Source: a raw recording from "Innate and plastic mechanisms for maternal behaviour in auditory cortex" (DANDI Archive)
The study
Pups away from the nest emit ultrasonic distress calls, and virgin female mice can learn to retrieve them while co-housed with a mother and litter. The authors imaged calcium in excitatory or inhibitory auditory cortex neurons while playing tones, pup calls, or calls morphed faster or slower, to ask how much call sensitivity is innate and how experience and oxytocin affect it.

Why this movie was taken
It is one of many recordings comparing females of different pup experience. This C57BL/6 virgin female (NV58; also filed under NV63, same treatment group) was co-housed while slowed calls were played, and imaged in vivo 24 h after first retrieving pups. Two prototypical calls (with the most common interval between syllables) and one non-prototypical call were played; sound times are not stored. One grey panel: two-photon imaging of a calcium indicator (not named) in excitatory neurons; brighter means more calcium, which rises with firing. Clip 0 to 58.62 s, 230 frames, about 0.26 s apart, from raw frames 154-387 of 1220. Running mean of 5 frames (1.3 s), so fast events are blurred; lightly smoothed, fixed contrast, no motion or bleaching correction; flickering grain is photon noise. Scale unknown; orientation may be rotated or mirrored.

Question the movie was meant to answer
Do excitatory neurons in this field change their calcium signal while pup calls are played, and if so which cells and when?

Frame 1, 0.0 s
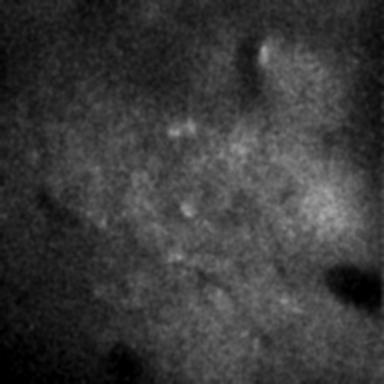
This patch of auditory cortex holds excitatory neurons embedded in neuropil, the mesh of dendrites and axons through which they exchange signals. When an excitatory neuron fires, voltage-gated channels admit calcium, the indicator binds it and brightens, and the signal decays as the cell pumps calcium out. Sound reaches these cells through the thalamus and cortical inputs, while local inhibition limits which ones fire. In this virgin female, which began retrieving after co-housing with slowed calls, the experiment asks which neurons respond to prototypical and non-prototypical calls. Slowed-call experience might have shifted that tuning, but one recording cannot show it.

At this moment the indicator gives a diffuse neuropil glow with a few compact brighter spots: a close pair, a rounder one near the centre, and an elongated one beside a dark channel. They are probably labelled somata or thick processes, but a single frame cannot separate high calcium from strong indicator expression. The broad bright patch near the large dark oval is too diffuse to be one cell, and may be dense or out-of-focus labelled neuropil. The dark oval and channels are probably blood vessels, which exclude indicator and shadow tissue below. This frame therefore sets a reference; firing must be judged from later brightening.

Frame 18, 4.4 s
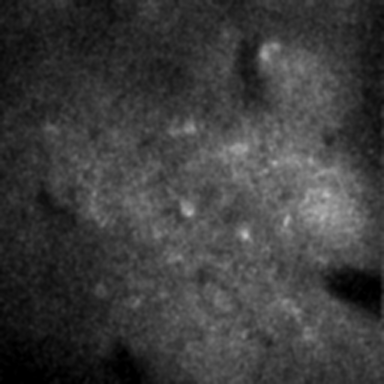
One excitatory neuron, below and to one side of the rounder central cell, fires a brief burst, probably several spikes in quick succession. It is indistinguishable from neuropil at first, emerges by 1.5 s, peaks around 2.6 s and has lost more than half of its rise by 4.4 s. Its calcium rises together in a compact body and a short tapering process, probably the soma and the base of a dendrite. The fall fits pumps and exchangers clearing calcium after spiking stops, though averaging blurs the true onset. Two weaker rises accompany it: one member of the close pair brightens from about 1.8 to 2.8 s, and the cell beside the dark channel brightens by 2 s, when it also takes on a hooked outline. Most other structures do not follow, so this is sparse firing rather than a field-wide wave.

As that cell fades, a thin elongated structure near the diffuse bright patch brightens, perhaps a dendrite, although a slight focus change could contribute. Without sound times, the bursts could be call-evoked or spontaneous.

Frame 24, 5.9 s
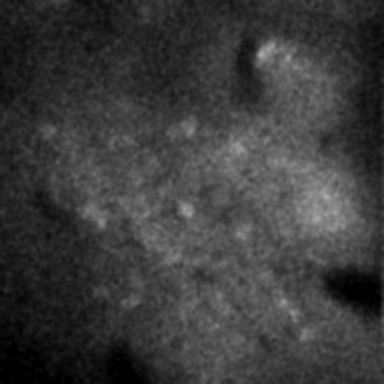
No new neuron fires clearly in this interval; the signals already up decline. The tapering neuron below and to one side of the central cell continues to clear calcium: still raised at 4.4 s, it dims until about 5.1 s, then lingers as a faint, broader smudge. Calcium clearance would explain the dimming, but not readily the blurring.

The thin process near the bright patch fades over the same second, and so do fine puncta nearby, while other detail emerges beside the dark channel and along a slender process toward the large vessel. Such mixed gains and losses suggest that the tissue moved slightly through focus, perhaps with breathing or body movement. This weakens the reading of the thin process as an active dendrite. The central cell stays nearly constant, so its brightness looks like a stable baseline. No field-wide response to a call is evident.

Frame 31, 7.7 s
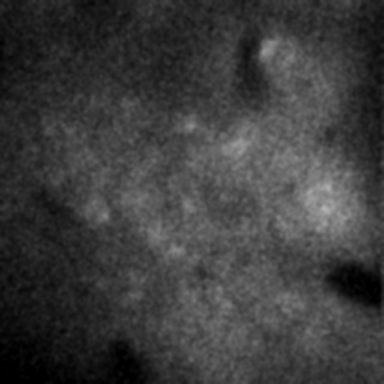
No excitatory neuron shows a clear burst here; the tissue probably moved, bringing a slightly different layer of cells and processes into focus. The central cell holds its brightness until about 6.4 s, dims by 7.2 s and is barely distinct from neuropil at 7.7 s. Calcium clearance alone could dim one cell, but the slender process toward the large vessel and a small spot beside the central cell fade over the same second. Meanwhile the vessel's outline changes, and several landmarks shift together in the same direction. Breathing or body movement can displace cortex this way.

An elongated structure between the close pair and the diffuse bright patch broadens and brightens by 7.2 s, and the patch gains a more compact core. Either could be new calcium, but both coincide with the shift, so neither is secure evidence of firing. My earlier reading of the central cell as a stable baseline no longer holds. Neuropil shows no field-wide rise, so no call response is identifiable.

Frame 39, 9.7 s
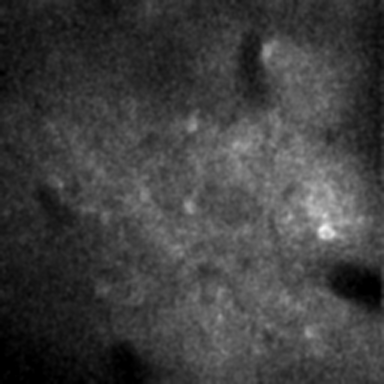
An excitatory neuron at the edge of the diffuse bright patch, on the side facing the large vessel, probably begins to fire. It is not distinct from neuropil at 9.0 s, emerges by 9.5 s and is the brightest structure in the field at 9.7 s. Its rim outshines its centre, as expected if the indicator fills the cytoplasm but is largely excluded from the nucleus, although its small size leaves a thick process possible. The tissue's displacement peaks near 8.2 s and is already easing, and the vessel beside the cell barely moves while it rises, so a sideways shift cannot explain the signal; a focus change could add to it. This is not the patch's earlier core, which lay farther from the vessel and has dispersed.

A small spot beyond the vessel also appears by 9.5 s, perhaps a second, weaker response. The central cell re-emerges by about 8.4 s while the pair near the left-hand vessel fades, fitting continued focus drift. Neuropil across the field brightens slightly after 9 s, by about 4 per cent, so input to the area may be rising just after the brain moved. No link to a call can be drawn.

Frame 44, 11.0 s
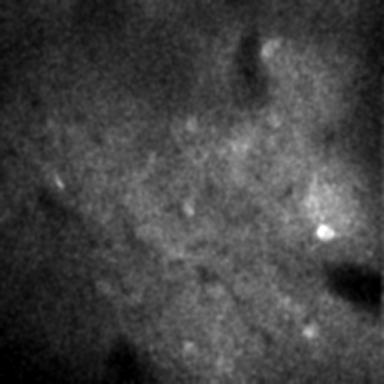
Activity spreads through the field: the neuropil brightens almost everywhere while the excitatory neuron beside the large vessel goes through a strong calcium transient. That neuron brightens quickly from 9.7 s, peaks around 10.2 to 10.8 s and eases by 11.0 s, so clearance may be starting to outpace entry. Its dim centre vanishes by 10.2 s, probably because the display saturates rather than because the nucleus fills, which also hides the peak's height.

The neuropil signal gains another 5 per cent or so from 9.7 s. Neuropil pools many axons and dendrites, so a rise this broad suggests that many inputs are active together (as in visual cortex, PMC5519560), rather than one cell. The spot beyond the vessel keeps brightening, and a small cell far below the centre emerges by 10.8 s; both probably belong to the same active episode. A thin process beside the left-hand vessel sharpens by 10.5 s.

The tissue is still settling after its displacement near 8 s, so refocusing may add to these rises. Movement-linked arousal, a sound, or both could drive them. Elsewhere, tones can themselves trigger whisking with small body twitches (PMC13326863), so movement and sound are hard to separate here.

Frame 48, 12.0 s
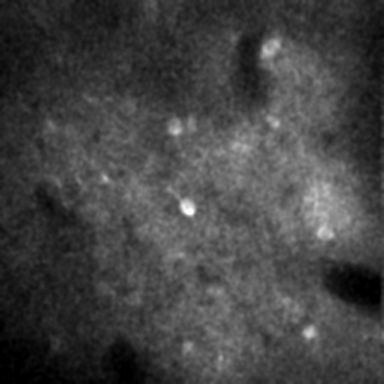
The field-wide neuropil rise reaches its height at about 11.5 s, roughly 15 per cent above its level at 8.7 s, and several excitatory neurons fire within a second of it. The central cell stays near its earlier level until 11.5 s, rises slightly by 11.8 s and jumps by 12.0 s to become the brightest in the field. A thin process leaving its body lights up at the same time, probably a dendrite sharing the calcium entry as spikes spread back into it. Such a large, local jump favours a spike burst over focus drift.

One member of the close pair climbs steeply from 11.3 s. The small cell far below the centre and a neighbour nearer the field's edge peak around 11.5 to 11.8 s and already decline at 12.0 s, while the spot beyond the large vessel is still climbing. The neuron beside the large vessel dims steadily, as clearance would produce, and its interior turns patchy again.

So many cells together with brighter neuropil suggest shared drive to this patch of cortex, perhaps a sound or an arousal change following the movement near 8 s. Refocusing as the tissue settles probably adds to the weaker signals. Neuropil has begun to fall by 12.0 s, and no link to a call can be shown.

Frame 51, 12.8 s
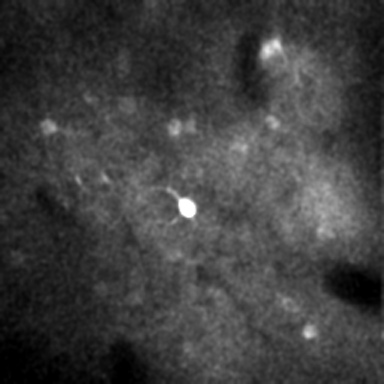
The central neuron's calcium transient keeps growing and reaches its dendrites as the field-wide neuropil rise fades. Its soma fills the display's brightness range by 12.3 s and stays there, so its peak is hidden and its apparent enlargement is probably display saturation rather than swelling. The first process brightens and can be followed farther along a curve, while a second, faint at 12.3 s, is clear by 12.8 s. Back-propagating spikes opening dendritic calcium channels would explain this, and averaging would stretch even an abrupt onset into such a ramp. The attached processes strengthen its identification as a neuron.

Other cells outlast the neuropil rise at their own pace. The bright member of the close pair peaks near 12.3 s, the spot beyond the large vessel near 12.5 s, and a compact cell above the left-hand vessel is still emerging, as is the signal beside the dark channel, where a thin process is now visible. The neuron beside the large vessel and the small cell far below the centre fade, as clearance predicts. These unequal rises and falls fit separate bursts within one episode better than a single focus change, though drift may contribute. Neuropil has lost most of its gain by 12.8 s; whether a call began the episode is unknown.

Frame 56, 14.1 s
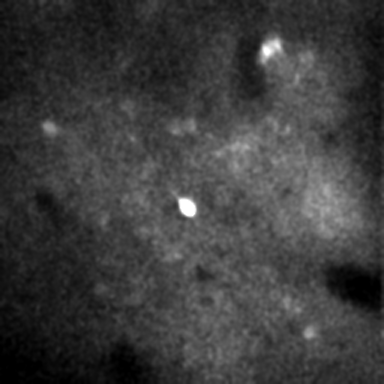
The central neuron probably starts to clear calcium, and its dendrites lose their signal first. The soma still exceeds the display range, but the saturated area is largest around 13.1 to 13.3 s and has shrunk by about a fifth at 14.1 s. Its processes hold until about 13.1 s, then fade, leaving only a faint stump of the first. Dendrites can clear calcium faster than a soma because they have more membrane per volume. Yet thin processes are also the first lost when focus shifts, and a thin strand near the close pair and small dark gaps below the central cell sharpen meanwhile, so focus drift may contribute.

The episode's other cells also recover: the bright member of the close pair, the spot beyond the vessel and a small cell below the dark channel dim, and the neuron beside the large vessel sinks toward neuropil. The cell above the left-hand vessel peaks near 13.3 s and then eases. The cell beside the dark channel does the opposite and reaches the display limit by about 13.8 s, so it is probably firing in its own right. Neuropil has returned close to its earlier level, which ends the shared rise without saying what caused it.

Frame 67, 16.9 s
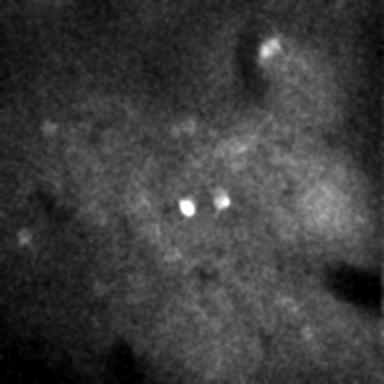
A third excitatory neuron, just beside the central cell on the side facing the bright patch, begins a calcium transient, probably a spike burst. It is indistinct from neuropil at 15.9 s, emerges by 16.4 s and is much brighter by 16.9 s. Calcium signal is strongest on one side of its body, and a short stub below may be the base of a dendrite. A weaker spot beyond the left-hand vessel rises over the same second, probably another neuron firing; tissue displacement is now small, so focus drift is a weaker explanation. Shared input could drive both.

A modest field-wide neuropil rise, about 5 per cent, peaks near 15.7 s, just before these two cells emerge, which fits a pulse of common input. It is much smaller than the one at 11.5 s.

The central neuron is clearing calcium: its saturated area has shrunk since 14.1 s and its last process has disappeared, though its core still hides the true level. The cell above the left-hand vessel and the spot beyond the large vessel fade gradually, as clearance would produce. The cell beside the dark channel dims slightly. No link to a call can be identified.

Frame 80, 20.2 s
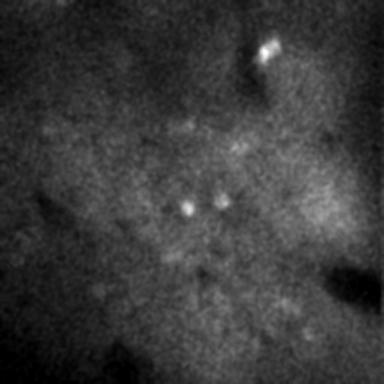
Two neighbouring excitatory neurons, the central cell and the third cell beside it, now clear calcium together. The third cell peaks around 17.4 s, then falls quickly to about 19.2 s and more slowly to 20.2 s, and its stub is lost by 17.9 s. This fits a brief burst followed by pumping and buffering, with clearance slowing as calcium falls. The central cell drops out of display saturation by about 18.4 s. Its signal has lasted about 8 s, longer than that of the neuron beside the large vessel, so it probably fired longer or took on a larger calcium load.

The spot beyond the left-hand vessel peaks near 17.2 s and halves in just over a second, a quick rise and slower fall like a calcium transient, which strengthens the case that it is another neuron in a brief burst. The cell beside the dark channel climbs again after 18.7 s and touches the display limit by 19.7 s, probably renewed firing. No other new neuron clearly fires, and neuropil shows no field-wide rise to suggest a call response.

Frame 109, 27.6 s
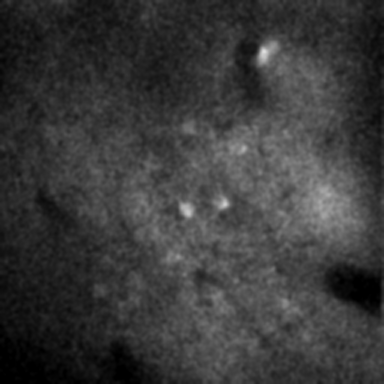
Three excitatory neurons fire separately. The cell beside the dark channel bursts strongly: it steps up after 20.7 s, saturates the display, peaks near 22.0 s and declines from about 23 s, with a smaller shoulder around 25 to 26 s. The central cell stops falling and fires again more weakly: it dips near 24.3 s, nearly doubles its signal by 25.6 to 25.9 s and eases afterwards, consistent with a short run of spikes. The third cell finishes clearing calcium, is lost in neuropil from 24.1 to 26.4 s, and is distinct again by 27.6 s, brightest on one side as in its first transient. It therefore probably fires again about 11 s after its first burst.

Recurring input could explain that repeat, but without sound times it may be spontaneous. The dark channel's outline also changes by 27.6 s, so refocusing may contribute, though the central cell is dimming at that moment.

At 21.5 s a thin process crosses the bright patch and a small spot appears nearby; both are gone by 22.8 s, so brief dendritic calcium or a focus shift is possible. Neuropil shows only small ripples in this interval.

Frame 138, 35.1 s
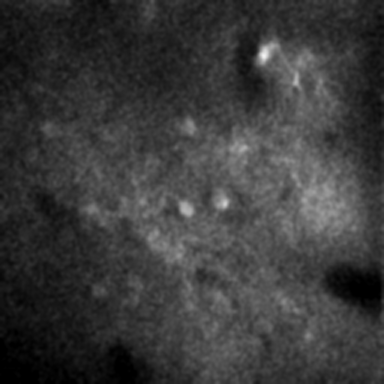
Three excitatory neurons fire in turn. The third cell, beside the central one, brightens further to a peak near 28.7 s, confirming the second burst I had called probable, then clears calcium until it is barely distinct at 33.8 s. The cell beside the dark channel rises abruptly from 29.9 s, exceeds the display range by 30.2 s, is strongest around 31 to 32 s and leaves saturation near 34 s. This repeats its burst near 22 s at similar apparent size, although saturation hides both peaks. One member of the close pair climbs from about 31.2 s, peaks at 32.5 s and has lost most of its rise by 33.8 s, probably a brief burst; it is not the member that fired near 12 s.

At 35.1 s the third cell is bright again, so its activity recurs. A thin branching process also appears beside the dark-channel cell, perhaps carrying dendritic calcium. That cell's soma is dimming, however, and fine processes emerge elsewhere, so refocusing may explain the process. The central cell changes little.

Neuropil ripples by only 2 to 3 per cent, with one small crest near 28.7 s alongside the third cell's burst. That may mean shared input, but it does not identify a call response.

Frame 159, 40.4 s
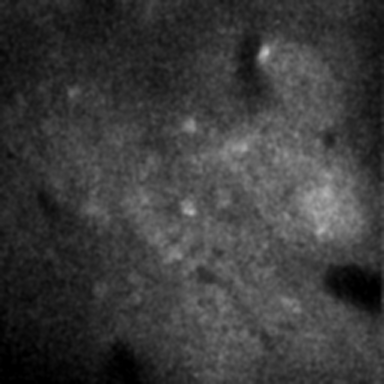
Another excitatory neuron, a ring-shaped cell below the central one, probably fires a brief burst. It is faint at 35.1 s, stands out as a bright ring by 35.8 s, peaks near 36.2 s and fades through 36.9 and 37.9 s toward neuropil. It is distinct from both members of the close pair, which lie on the other side of the central cell. The ring suggests indicator in the cytoplasm around a dim nucleus, and the quick rise with slower fall fits calcium entry followed by clearance.

The third cell peaks near 35.7 s and then clears its calcium, with a pause around 37 to 38 s, until barely distinct at 40.4 s. The dark-channel cell declines more slowly. The branching process beside it peaks at 35.8 s, while that soma dims, and is gone by 37.9 s; it may belong to another cell, or focus may have shifted. The neuropil around it brightens with it.

The central cell changes little. A small cell beyond the one above the left-hand vessel brightens in steps to about 39.7 s, and at 40.4 s a small spot at the bright patch's edge, where the large-vessel neuron fired, may signal renewed activity. Neuropil shows no strong field-wide rise, so no call response is identifiable.

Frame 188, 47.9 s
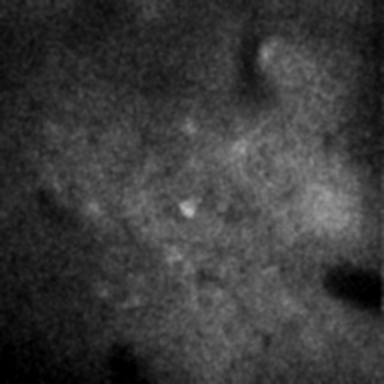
The third excitatory neuron fires again, then the central cell beside it becomes more active. The third cell, barely distinct at 40.4 s, is bright by 41.7 s and strongest on one side of its soma, as in its earlier bursts. It then clears calcium over about 3.5 s and is nearly lost by 45.3 s. The central cell rises more gradually from about 44.0 s, is brightest near 46.6 s and stays raised at 47.9 s. This weaker response suggests fewer spikes or a lower rate than in its earlier saturating transient. Because one neighbour rises while the other falls, a shared focus shift explains the pair poorly.

The neuron beside the large vessel probably gives a brief, small burst: the spot at the patch's edge becomes a faint ring at 41.7 s and is gone by 43.0 s. The dark-channel cell falls further by 47.9 s, with fluctuations. Neuropil shows no sustained general rise, so any link to a call remains unknown.

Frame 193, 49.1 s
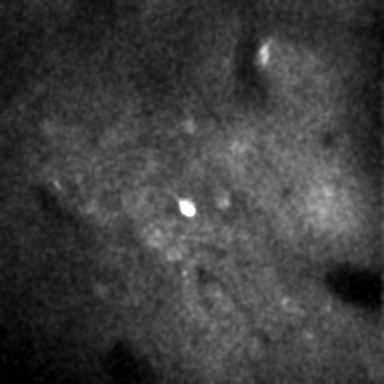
The central excitatory neuron fires its second saturating burst, and other cells join it within about a second. Its soma, still moderately raised at 47.9 s, brightens quickly and reaches the display limit from about 48.4 to 48.6 s, so added spikes are loading calcium faster than it can be cleared. A thin process on the side away from the third cell emerges alongside the soma, probably a dendrite carrying back-propagated spikes.

The dark-channel cell reverses its decline and brightens from 48.6 s, and the third cell begins to rise by 49.1 s. The ring-shaped cell below the central one, which burst near 36 s, also rises from 48.6 s, probably firing again.

Neuropil across the field brightens by roughly 5 per cent over the same second. This is far smaller than the rise at 11.5 s, but together with the near-coincident cells it suggests a pulse of shared input, perhaps a sound. Fine puncta sharpen while other small spots and streaks fade, so refocusing may add to the weaker changes. Without sound times a call response remains unproven.

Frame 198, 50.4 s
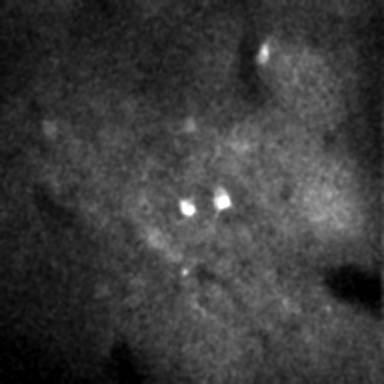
The third excitatory neuron, beside the central cell, now fires its strongest burst, so two neighbours hold high calcium together. Its soma climbs from 49.1 s, saturates on one side from about 49.7 s and stays high at 50.4 s, while a process below it emerges from 49.7 s, probably a dendrite receiving back-propagated spikes. The dimmer side also brightens; it may be nucleus-rich cytoplasm or an overlapping cell.

The central neuron is probably starting to clear calcium: its saturated area shrinks after 49.7 s and its first process fades. A fainter process on its opposite side appears meanwhile, so refocusing may contribute. The dark-channel cell peaks near 49.8 s, then dims. Its rise about a second before the third cell's peak keeps shared input possible, though not synchronous firing.

The ring-shaped cell below the central one peaks near 49.9 s and begins a slower fall, the time course of a calcium transient, which supports firing over refocusing. A cell above the left-hand vessel emerges weakly. Neuropil crests near 49.5 s, about 5 per cent up, and is back to its earlier level at 50.4 s, so a brief common input remains plausible while a call response stays unproven.

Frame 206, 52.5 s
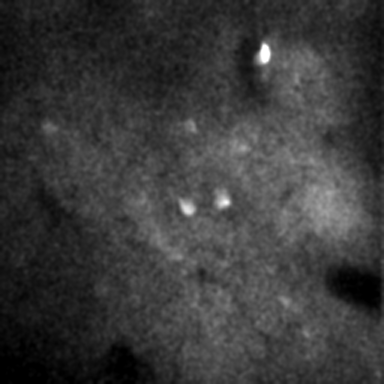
The excitatory neuron beside the dark channel fires another strong burst while the central pair recovers. It dims slightly until about 51.2 s, brightens by 51.7 s and saturates the display by 52.2 s, hiding its peak. The central and third cells fall steadily after 50.7 s, as calcium clearance predicts, and the third loses its lower process by 51.2 s. Because these somata move in opposite directions, a single focus shift explains the burst poorly. Firing has become staggered again.

The branching process beside the dark-channel cell reappears by 50.7 s, is clearest around 51.2 to 51.5 s and fades as that soma brightens. As at 35.8 s, its signal is out of step with the soma, so it probably belongs to another neuron or passes through focus. Refocusing is plausible, since the small spot below the central cell disappears over the same second. Neuropil shows no general rise, so no call response is identifiable.

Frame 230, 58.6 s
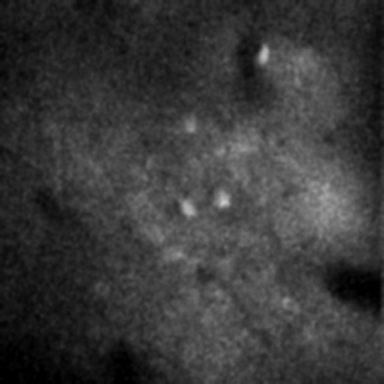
The two neighbouring excitatory neurons fire in turn again while the dark-channel cell recovers. The central cell reverses its decline, saturates the display from about 53.2 s, peaks near 54.5 s, then clears calcium to a moderate level by 58.6 s. The third cell does the opposite: it fades until about 55.5 s, rebounds by 56.6 s, brightest on one side as before, peaks near 57.1 s and dims by 58.6 s. Such opposite changes favour separate bursts over focus drift.

The dark-channel cell stays saturated to about 55.5 s, then falls steadily, as clearance predicts. The fading cell above the left-hand vessel and brief puncta below the central cell may reflect refocusing.

Since 28.7 s the third cell has peaked roughly every 6 to 9 s. Repeated sounds could pace it, but so could spontaneous activity. In this interval cells change calcium without a neuropil-wide rise, unlike the episodes near 11.5 and 49.4 s; lacking sound times, a link to pup calls stays unproven for either kind of activity.

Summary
Excitatory neurons in auditory cortex admit calcium when they spike and then pump it out, so indicator brightness follows firing with a slow decay. Here most bursts are sparse and staggered, but one episode involves the whole field. A cell near the centre bursts around 2.6 s. The tissue shifts near 8 s; then neuropil brightens almost everywhere, by about 15 per cent at 11.5 s, and falls by about 13 s. Around this rise the neuron beside the large vessel peaks near 10.5 s, several smaller cells peak from 11.5 to 13.3 s, and the central neuron saturates the display from 12.3 s, its signal spreading into dendrites. The third cell joins by 16.9 s, peaks near 17.4 s, and again near 28.7, 35.7, 42, 50.4 and 57.1 s. The dark-channel cell saturates repeatedly, near 14, 22, 31.5, 50 and 52 to 56 s. A ring-shaped cell fires near 36 and 50 s. The central cell fires again weakly near 26 s and strongly near 49 and 54 s; a 5 per cent neuropil rise accompanies the 49 s cluster. Local inhibition may help keep much of this activity sparse, though the movie does not show it. Refocusing probably explains some of the fainter changes.

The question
Partly answered. Some excitatory neurons clearly change their calcium: the large-vessel neuron (11.0 s), the central and third cells (16.9 s, and both still raised at 58.6 s), the dark-channel cell (22, 31.5 and 52 to 56 s) and the ring-shaped cell (36 and 50 s). The 0.0 s frame shows lower levels in these cells for comparison. Whether the calls drive them is not answered, because sound times are missing and the 1.3 s average blurs onsets. The shared rises at 11.5 and 49.4 s are the best candidates for common input, but arousal or movement could cause them and refocusing could add to the first. In awake rats, sounds strongly drive under 5 per cent of auditory cortex neurons at once (PMC2214813), so staggered firing does not exclude call responses either. Prototypical and non-prototypical calls cannot be compared, nor can effects of slowed-call experience.

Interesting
1. The field-wide neuropil rise at 11.5 s follows tissue movement by about 3 s. Elsewhere, tones can trigger small body twitches together with arousal (PMC13326863), so a sound, a movement, or both could start it. I am confident of the rise, but not of its cause. Sound times with face and wheel video, plus a calcium-insensitive marker to exclude refocusing, would separate these.

2. After 18 s, neuropil ripples by a few per cent, with crests mostly 3 to 5 s apart, and the third cell tends to rise with them, peaking every 6 to 9 s. Repeated sounds or a slow spontaneous rhythm could pace both. Confidence in the pairing is moderate, in a regular rhythm low. Aligning all 1220 raw frames to sound times, with silent trials as a control, would test this.

3. The central and third cells, close neighbours, often rise in opposite directions (44 to 47 s, 53 to 57 s), yet both are high near 50 s. They may have different tuning or be linked through inhibition; chance is also possible. Confidence is low. Correlations over the full recording, then paired recordings or single-cell photostimulation, could separate these.

